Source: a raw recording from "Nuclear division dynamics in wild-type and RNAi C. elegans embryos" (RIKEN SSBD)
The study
A collection of 3D time-lapse recordings of early C. elegans embryos, either wild type (N2) or with one gene silenced by RNAi, made to measure nuclear division dynamics.

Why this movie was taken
It is one recording of many, not chosen for what it shows, and may be uneventful. The embryo is filmed after RNAi of T08A11.2; the record does not say what the gene does or how well it was silenced. Imaging is label-free DIC, so there is no fluorescent marker and grey levels do not report any molecule. The six panels are six focal planes of the same embryo, 3.5 µm apart, in reading order; a nucleus can pass from one panel to the next. Scale 0.158 µm per pixel. There are 180 frames, 40 s apart, from 0 to 119.3 min; time since fertilisation is not recorded. Anterior is not marked. Each frame was shrunk and divided by its median brightness, so overall brightness changes over time cannot be read. 25 frames are missing and appear black; this is not biology.

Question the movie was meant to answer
When, where and in what manner do nuclei divide in an early embryo after RNAi of this gene, for comparison with wild type?

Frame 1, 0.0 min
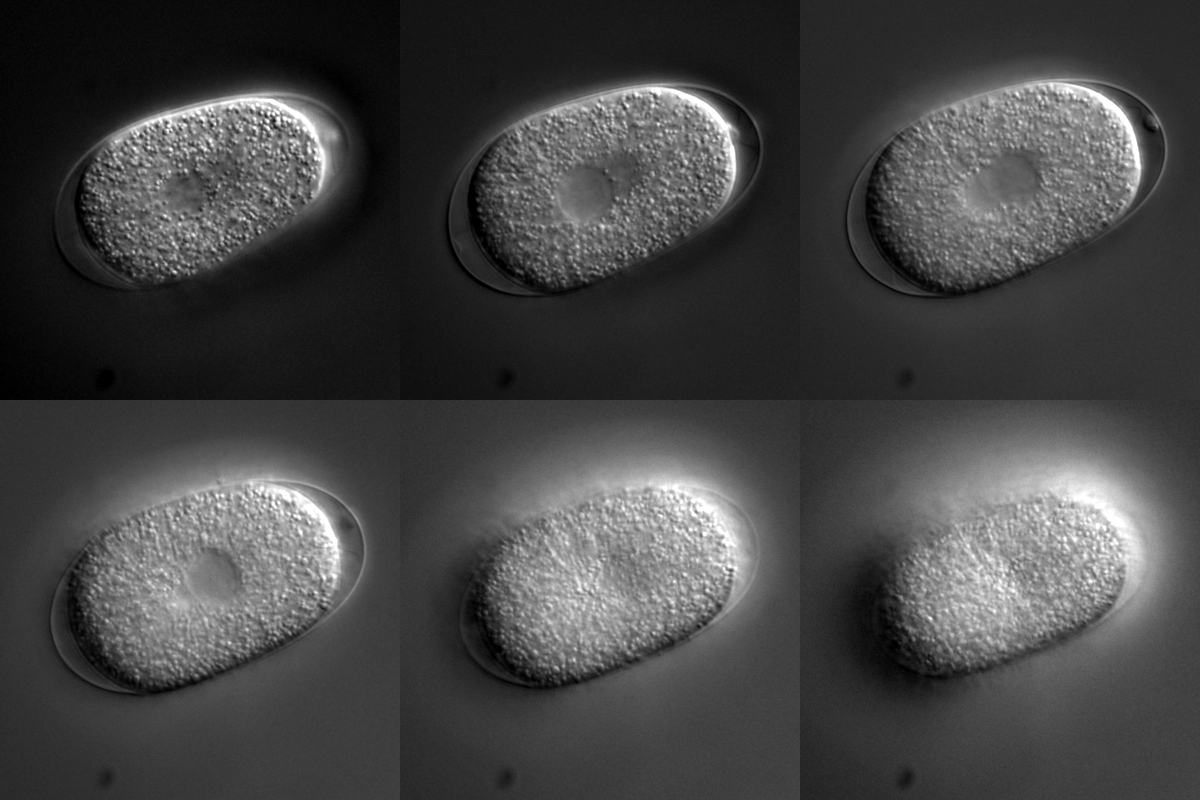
This is a one-cell *C. elegans* embryo shortly before its first mitosis. Yolk granules and other organelles fill the zygote and give it a rough DIC texture, while the nuclei exclude them and appear as smooth discs. An eggshell surrounds the cell, leaving fluid-filled space at both ends. Normally, the maternal pronucleus migrates to the paternal one and its two centrosomes. The pair then centres and rotates, and the spindle sets up along the long axis, shifts posteriorly and divides the zygote into a larger AB and a smaller P1, which then divide asynchronously.

Here the pronuclei appear to have met already and lie near the cell centre. A round clear disc in the second plane gives way to an elongated clear area in the third and a disc displaced along the long axis in the fourth, as expected for two apposed pronuclei stacked obliquely in depth. Their envelopes still look intact and no spindle or furrow is visible, so the zygote is probably in late prophase. A small body in the fluid at one end could be a polar body, which would hint at anterior.

From other work, T08A11.2 is annotated as *sftb-1*, a splicing factor. The movie tests whether its depletion alters division timing, position or geometry; nothing is visibly abnormal yet.

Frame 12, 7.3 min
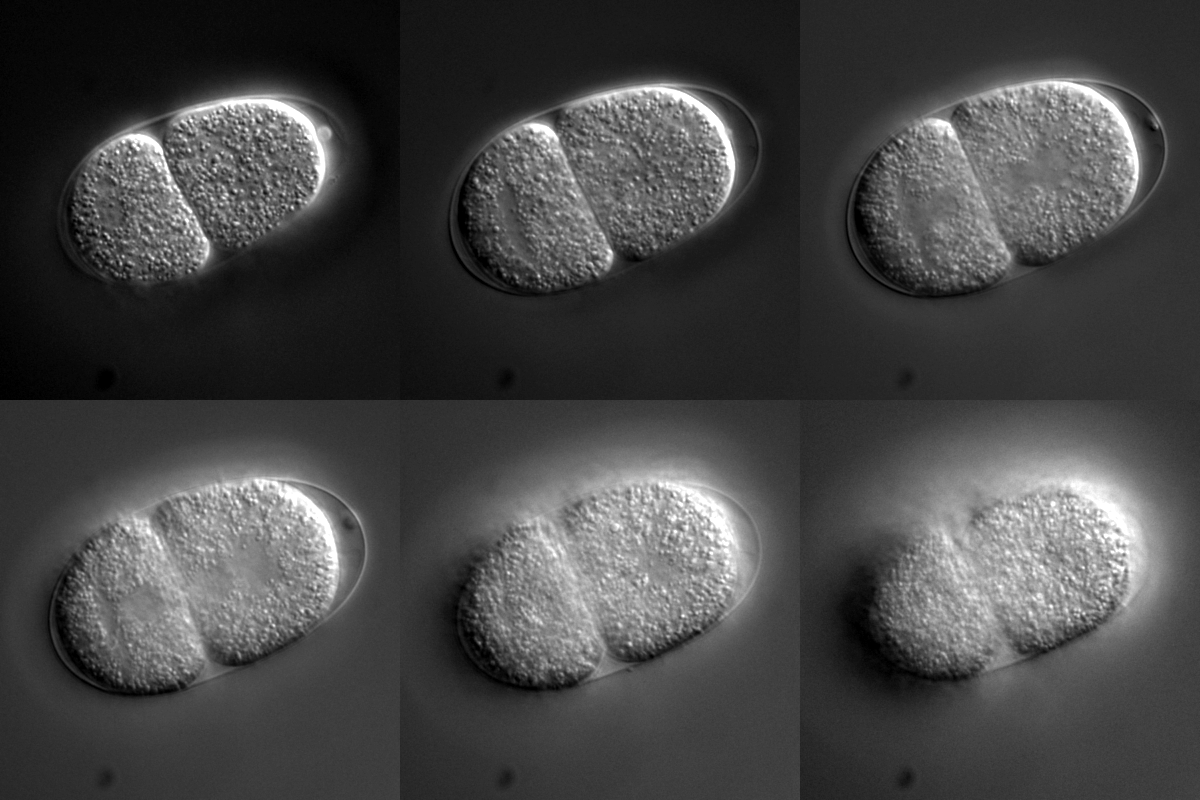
The zygote completes its first mitosis and cleaves asymmetrically. The pronuclear discs are still clear at 1.3 min but fade by 2.7 min, as their envelopes break down and cytoplasm mixes with nucleoplasm, so late prophase was a fair reading. By 4.0 min granule-poor zones lie along the long axis, where the spindle and its asters probably exclude yolk. At 6.0 min the actomyosin ring is closing: the outer planes already show a partition, while the middle planes show only opposing notches. By 7.3 min the boundary spans the cell.

The larger daughter bears the polar body-like structure, so it is probably anterior AB; the smaller, P1, has pushed into the fluid gap at its end. This fits posterior spindle displacement by stronger cortical pulling. P1's clear zone is stretched crosswise, while AB's is rounder, as in wild type, where the posterior centrosome is flattened in telophase. Crisp daughter nuclei are not yet visible, and nothing here departs clearly from wild type.

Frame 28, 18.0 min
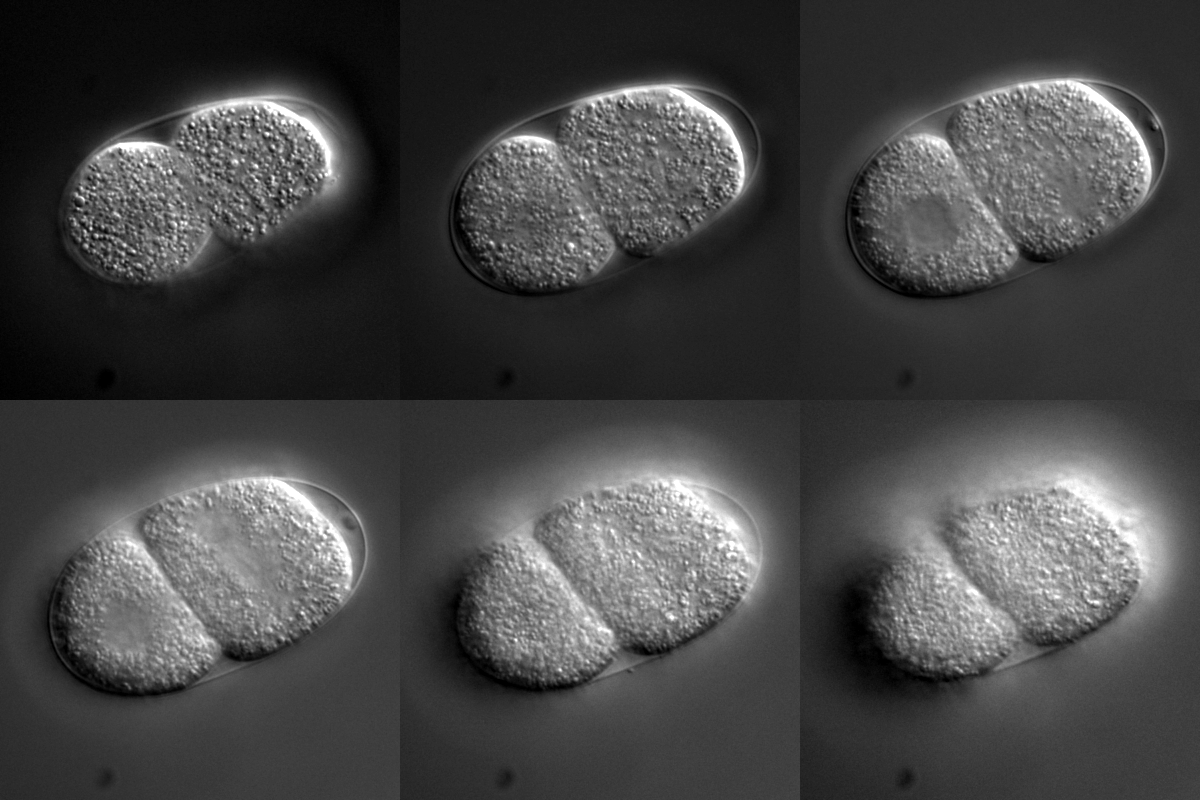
The embryo passes through its second interphase, and AB enters mitosis ahead of P1. By 9.3 min the nuclear envelopes have reformed, showing as small smooth discs that swell until about 12.7 min, as expected when nuclei import protein and decondense their chromatin. The P1 nucleus drifts toward the posterior cortex by 12.7 min, then returns toward the cell centre by 16.0 min. Microtubule forces on its centrosomes probably drive this return, as in normal P1 centration.

At 16.0 min AB has rounded and bulges into P1, suggesting rising mitotic cortical tension. By 18.0 min its nuclear disc is gone, leaving an elongated granule-poor zone lying obliquely. This is probably a tilted spindle, and AB is lengthening as the AB–P1 boundary slants. P1 keeps a distinct nucleus, so its envelope is probably intact.

AB dividing first matches wild type, where size and unequal cell-cycle regulators delay P1. It also supports the earlier AB and P1 assignments. No clear RNAi defect appears.

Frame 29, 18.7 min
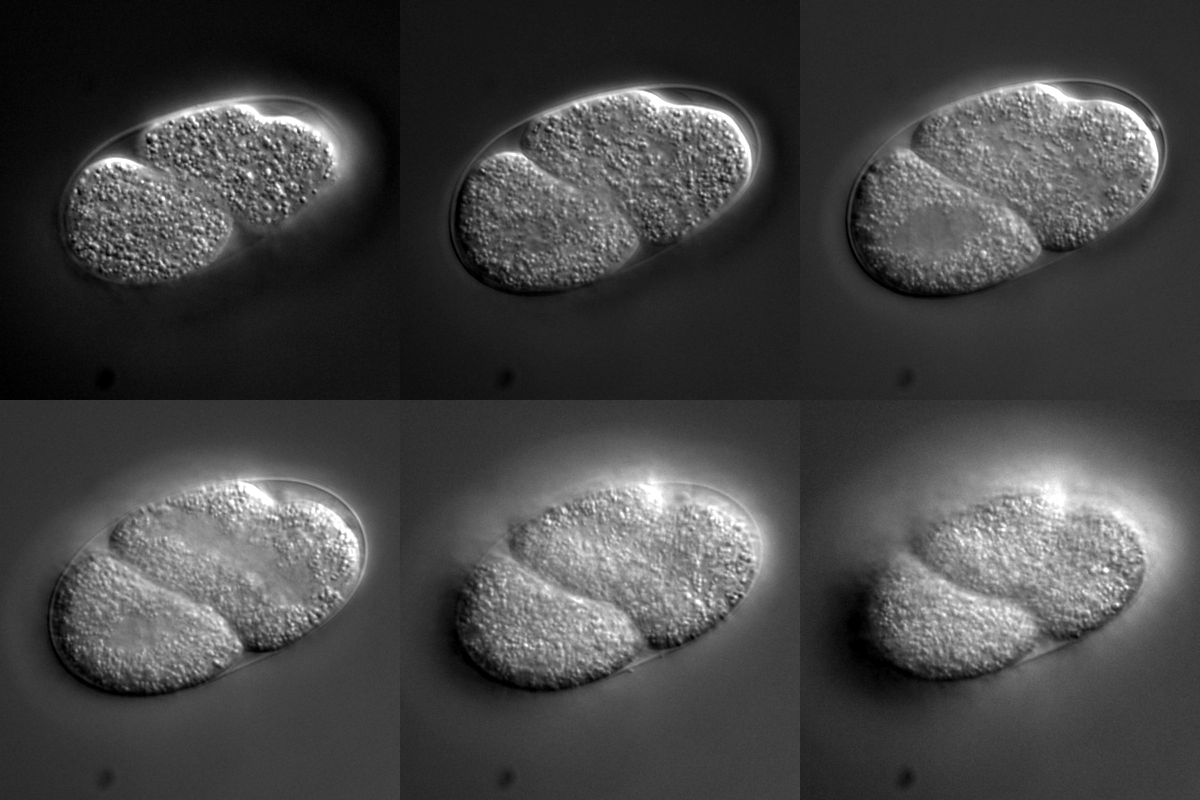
AB goes through anaphase and starts cytokinesis within 40 s. Its granule-poor zone has stretched into a longer oblique band in the fourth plane, as the spindle probably elongates and its asters push yolk aside. AB lengthens with it. The rigid eggshell leaves little room, so one end of AB slides over P1 and P1 is squeezed toward the opposite flank, tilting the AB–P1 boundary further.

A furrow now indents AB's free surface, roughly across the middle of the clear band, but no matching notch is evident on the side touching P1. Spindle signals probably activate RhoA and actomyosin there, and the contact-free cortex ingresses first, as in wild-type AB. The end sliding over P1 is probably future ABp, which would make that side dorsal.

P1's nuclear disc has become an elongated, blurred clear area, so its envelope is probably breaking down. P1 thus still trails AB, with no evident RNAi defect.

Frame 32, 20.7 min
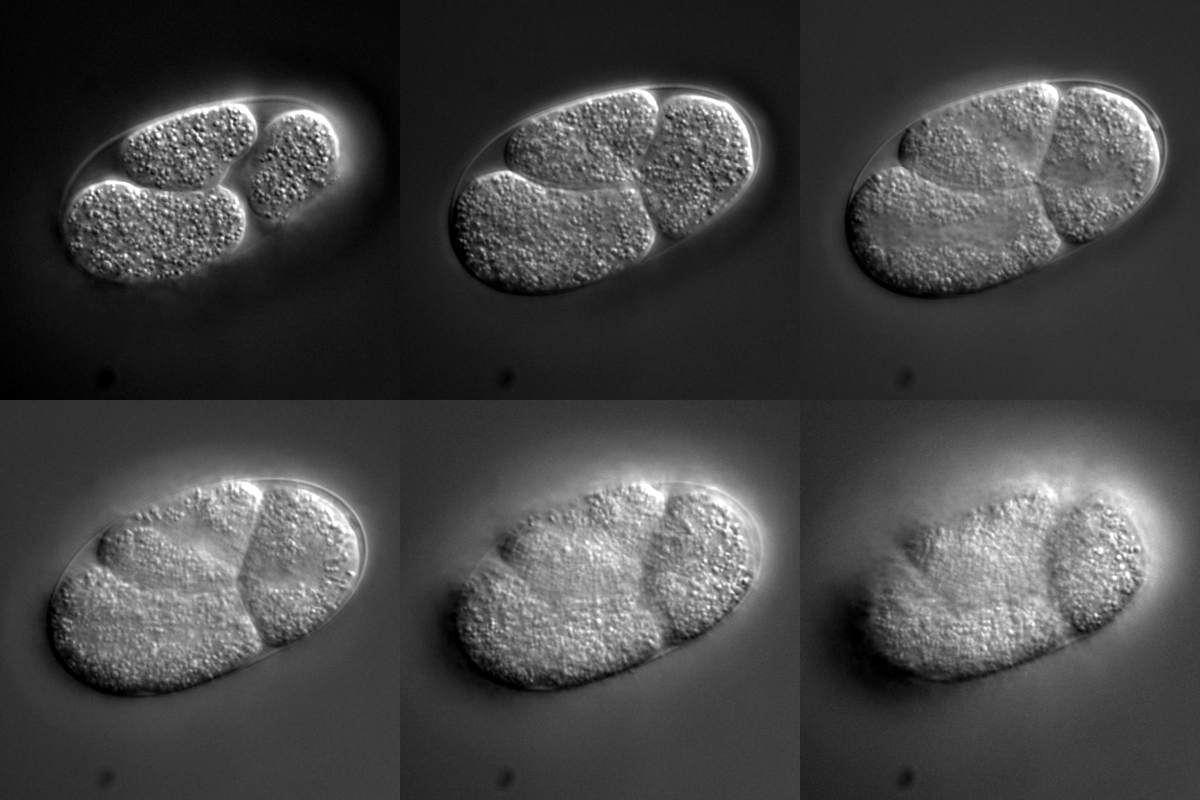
AB finishes dividing while P1 goes into anaphase. The AB furrow cuts inward mainly from the free surface, already deep at 19.3 min, and by 20.0 min a boundary separates the daughters in most planes. A closing ring that ingresses from one side would leave its midbody near P1, and at 20.7 min the membranes do converge where the two AB daughters meet P1. The daughter sliding over P1 is probably ABp and the end cell ABa, supporting the earlier dorsal assignment. Both hold granule-poor patches but no crisp nuclei, so their envelopes are probably just reforming.

P1's clear zone stretches into a band along the embryo's long axis, and the cell lengthens beneath ABp, becoming saddle-shaped. The spindle is therefore probably elongating along the anterior–posterior axis, roughly crosswise to AB's oblique division, as in wild type, where P1's centrosomes rotate beforehand. P1 has no furrow yet. It trails AB by about two minutes, so timing and geometry still look normal.

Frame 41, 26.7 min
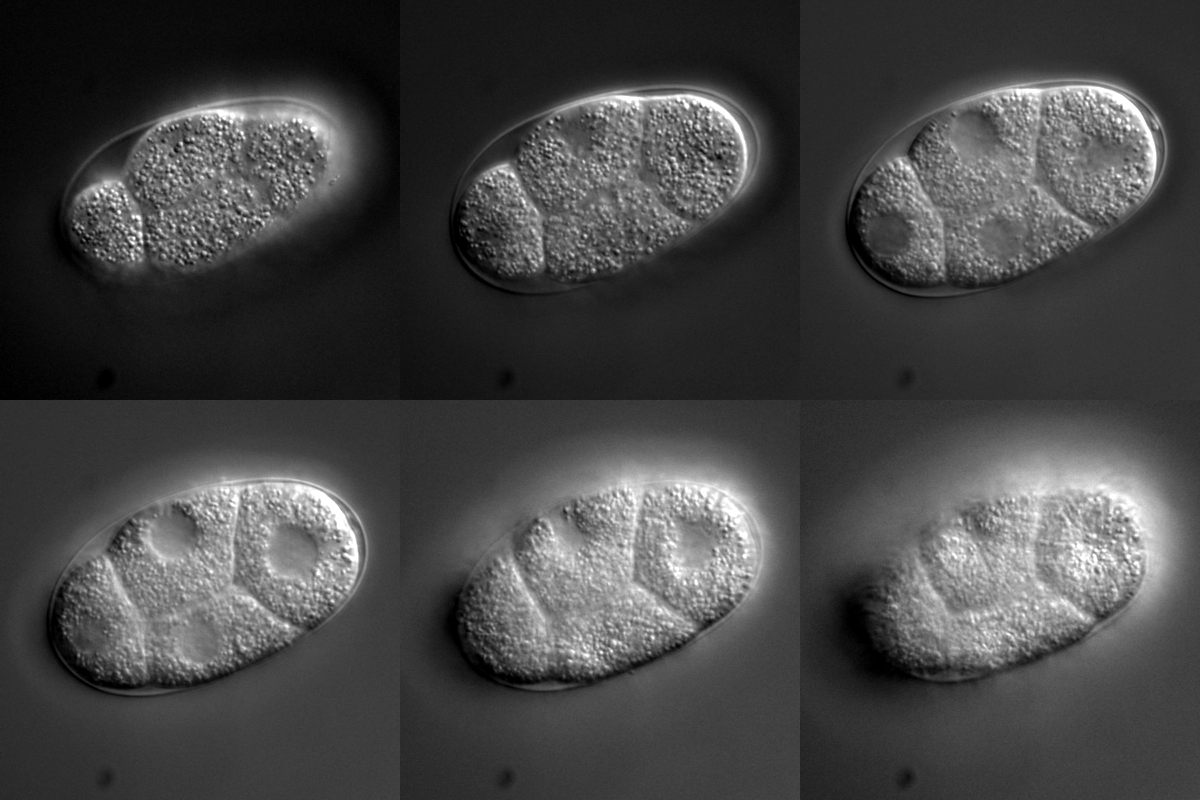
P1 finishes dividing asymmetrically, and the embryo enters interphase at the four-cell stage. P1's furrow is already cutting in toward its posterior end at 21.3 min, and by 22.7 min a boundary separates a small end cell, P2, from the larger EMS beneath ABp. This position fits a posteriorly displaced spindle, as in wild type.

Nuclei then reform. ABa's clear disc is recognisable by 22.7 min, and all four cells have nuclei by 26.7 min. Those of ABa and ABp are larger and crisper than those of EMS and P2, consistent with AB's head start and continuing nuclear import. ABp's nucleus sits close to its dorsal cortex.

The rounded cells also press together, closing the gaps and straightening their boundaries, probably as cortical tension relaxes and adhesion spreads. The resulting diamond puts P2 against both ABp and EMS, the contacts used for Notch and Wnt signalling in other work. No RNAi defect is evident.

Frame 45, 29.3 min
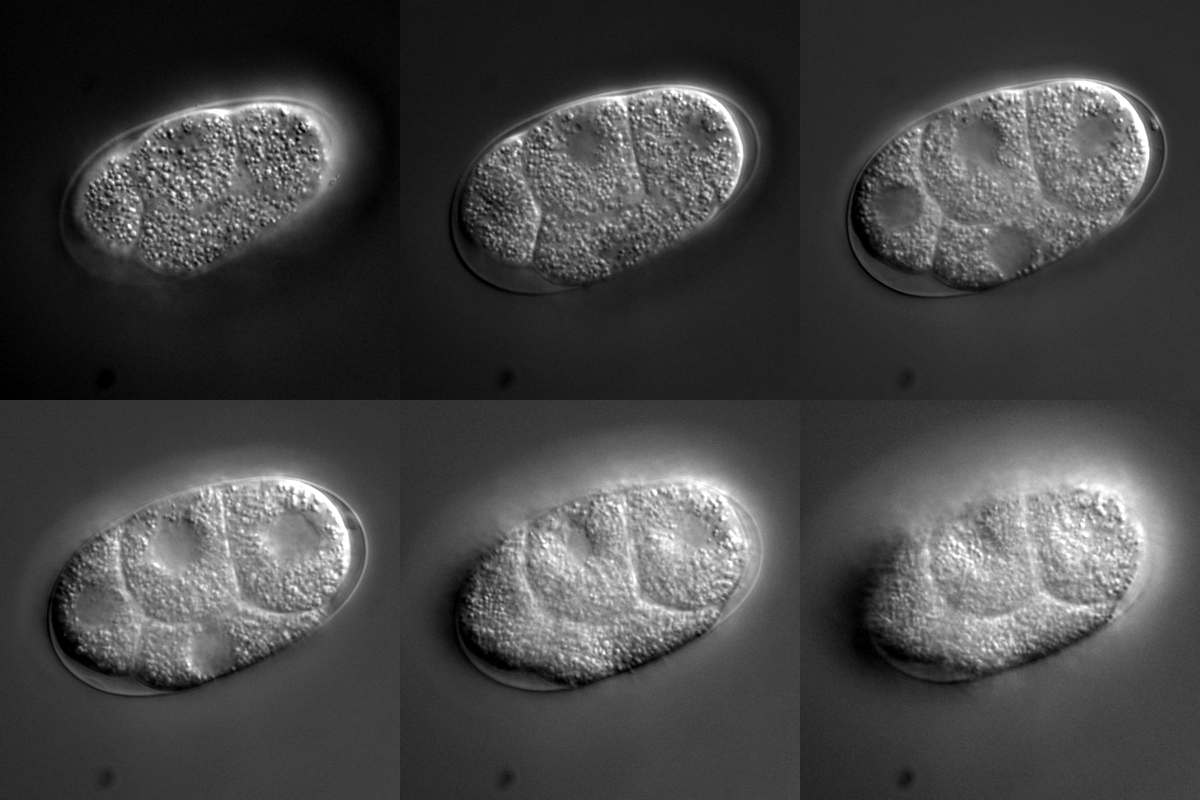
The four cells stay in interphase or early prophase while they rearrange inside the eggshell. P2 slides dorsally along the posterior end, closing the fluid gap beside ABp and opening one beneath itself and EMS. EMS spreads forward under ABa, whose lower boundary becomes rounded, while ABp bulges into EMS. Unequal cortical tension and adhesion probably drive this, with AB-derived cells stiffening as they near mitosis. The previous note's general relaxation therefore explains only the initial flattening, since these boundaries are now curving again.

The nuclei move too. ABp's leaves the dorsal cortex for the cell centre, probably drawn by microtubules on its separating centrosomes. EMS's approaches the ventral cortex, perhaps displaced by bulging ABp. ABa's becomes clearer in a shallower plane, so it has either moved within the cell or been carried by a slight roll of the embryo.

All four nuclei remain visible, and no spindle or furrow has appeared. The ABa and ABp outlines look softer by 29.3 min, but envelope breakdown is not established. No RNAi defect is evident.

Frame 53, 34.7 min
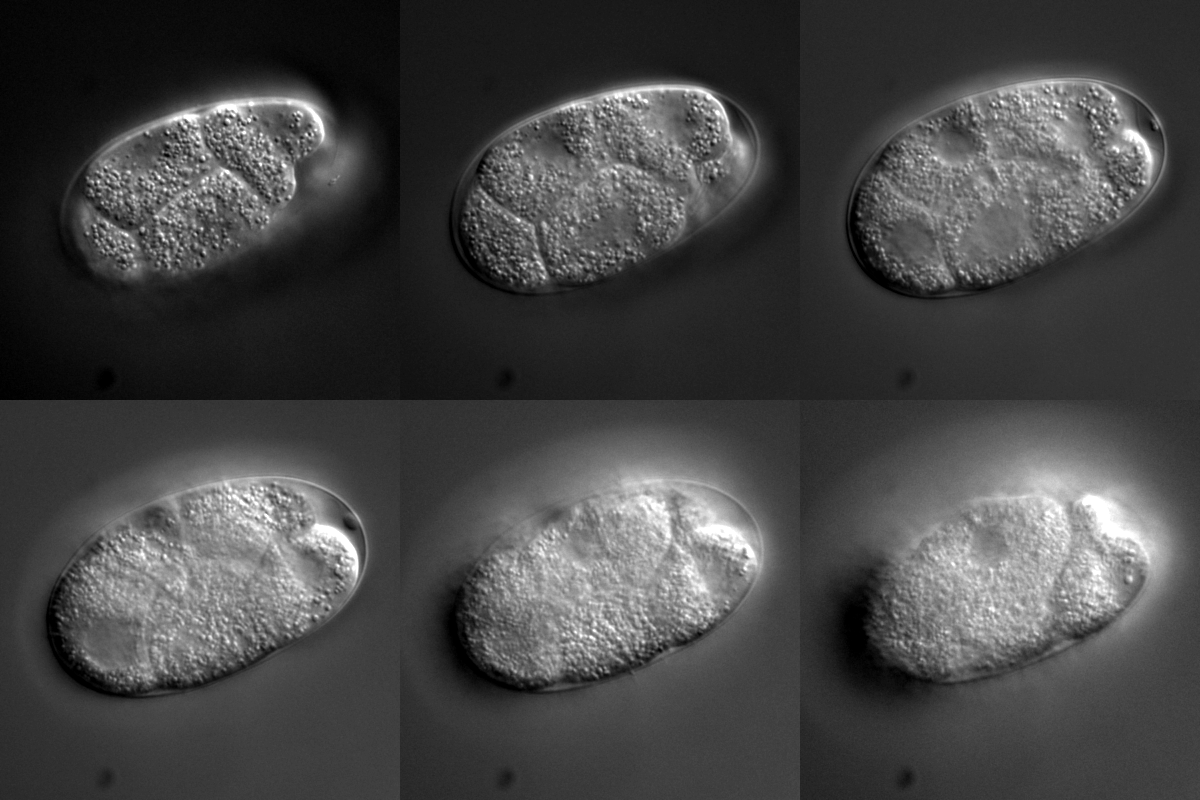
ABa and ABp divide almost together, taking the embryo to six cells while EMS and P2 lag. At 31.3 min each AB cell's nuclear disc has given way to small granule-poor patches, and by 32.0 min patches appear in both the shallow and deep planes. The spindles therefore probably point through the focal planes, along the left–right axis, as in wild type. By 34.7 min each plane set holds its own anterior and posterior AB daughters; cytokinesis itself fell in unrecorded frames.

The deep pair's boundary lies further anterior than the shallow pair's. In wild type, cortical flows and spindle skew bring the left daughters forward; with dorsal up and anterior right, the deep side would be left if the stack runs from the near side, so handedness looks normal.

EMS's nucleus leaves the ventral cortex, and its clear zone becomes large and diffuse, suggesting late prophase or envelope breakdown. P2 keeps a fainter disc and closes its fluid gap, while another opens at the anterior end. No RNAi defect is evident.

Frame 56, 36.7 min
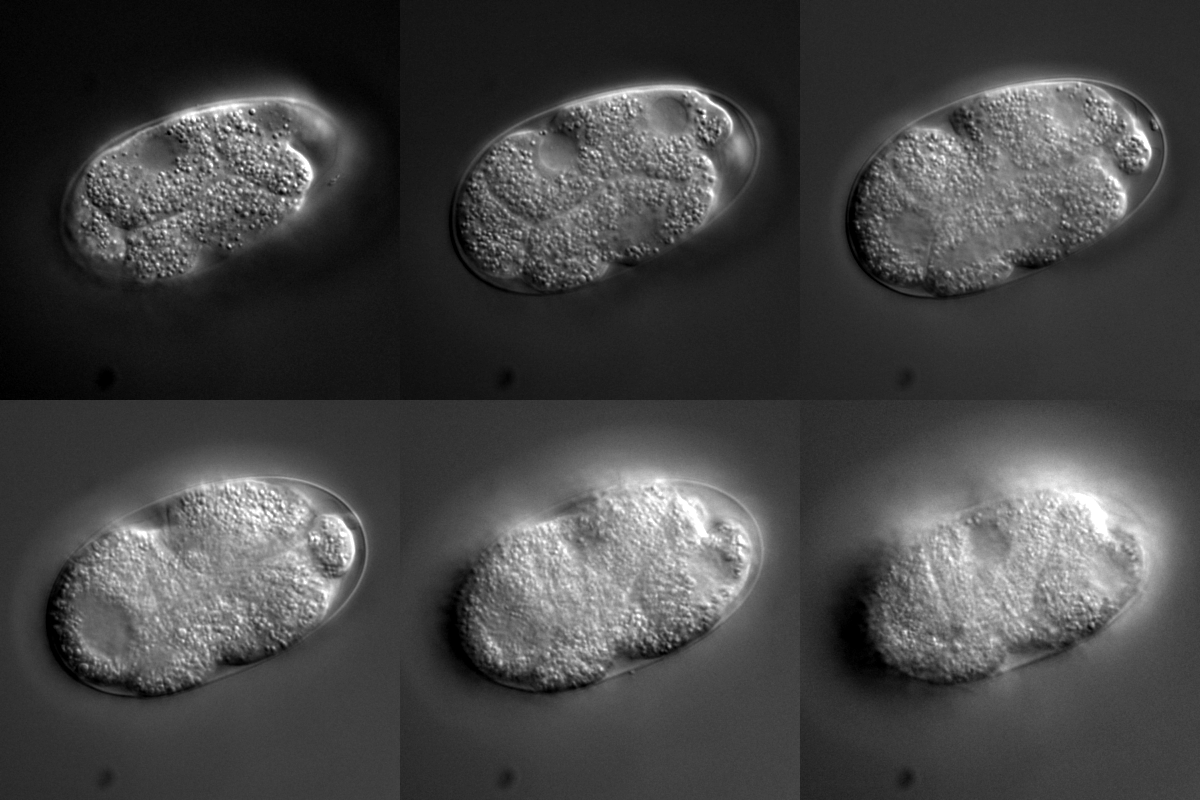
EMS goes through anaphase and begins cytokinesis, while P2 still holds back. EMS's large diffuse clear zone at 34.7 min stretches along the anterior–posterior axis and by 36.0 min is a narrow granule-poor band, probably an elongating spindle with its asters. By 36.7 min a furrow indents the ventral surface near mid-cell across several planes, with no matching notch where EMS meets the AB daughters. As in AB, the contact-free cortex ingresses first. EMS also lengthens, and its anterior end pushes under the AB daughters into the fluid gap. This axis should separate anterior MS from posterior E; in wild type, Wnt and Src signals from P2 help align the spindle this way.

The AB daughters return to interphase: by 36.0 min the near-side posterior daughter, probably ABpr, has a crisp round nucleus, and its anterior neighbour has one too. P2's nuclear disc remains distinct, so its envelope is probably intact. The order AB, EMS, then P2 looks normal, with no evident RNAi defect.

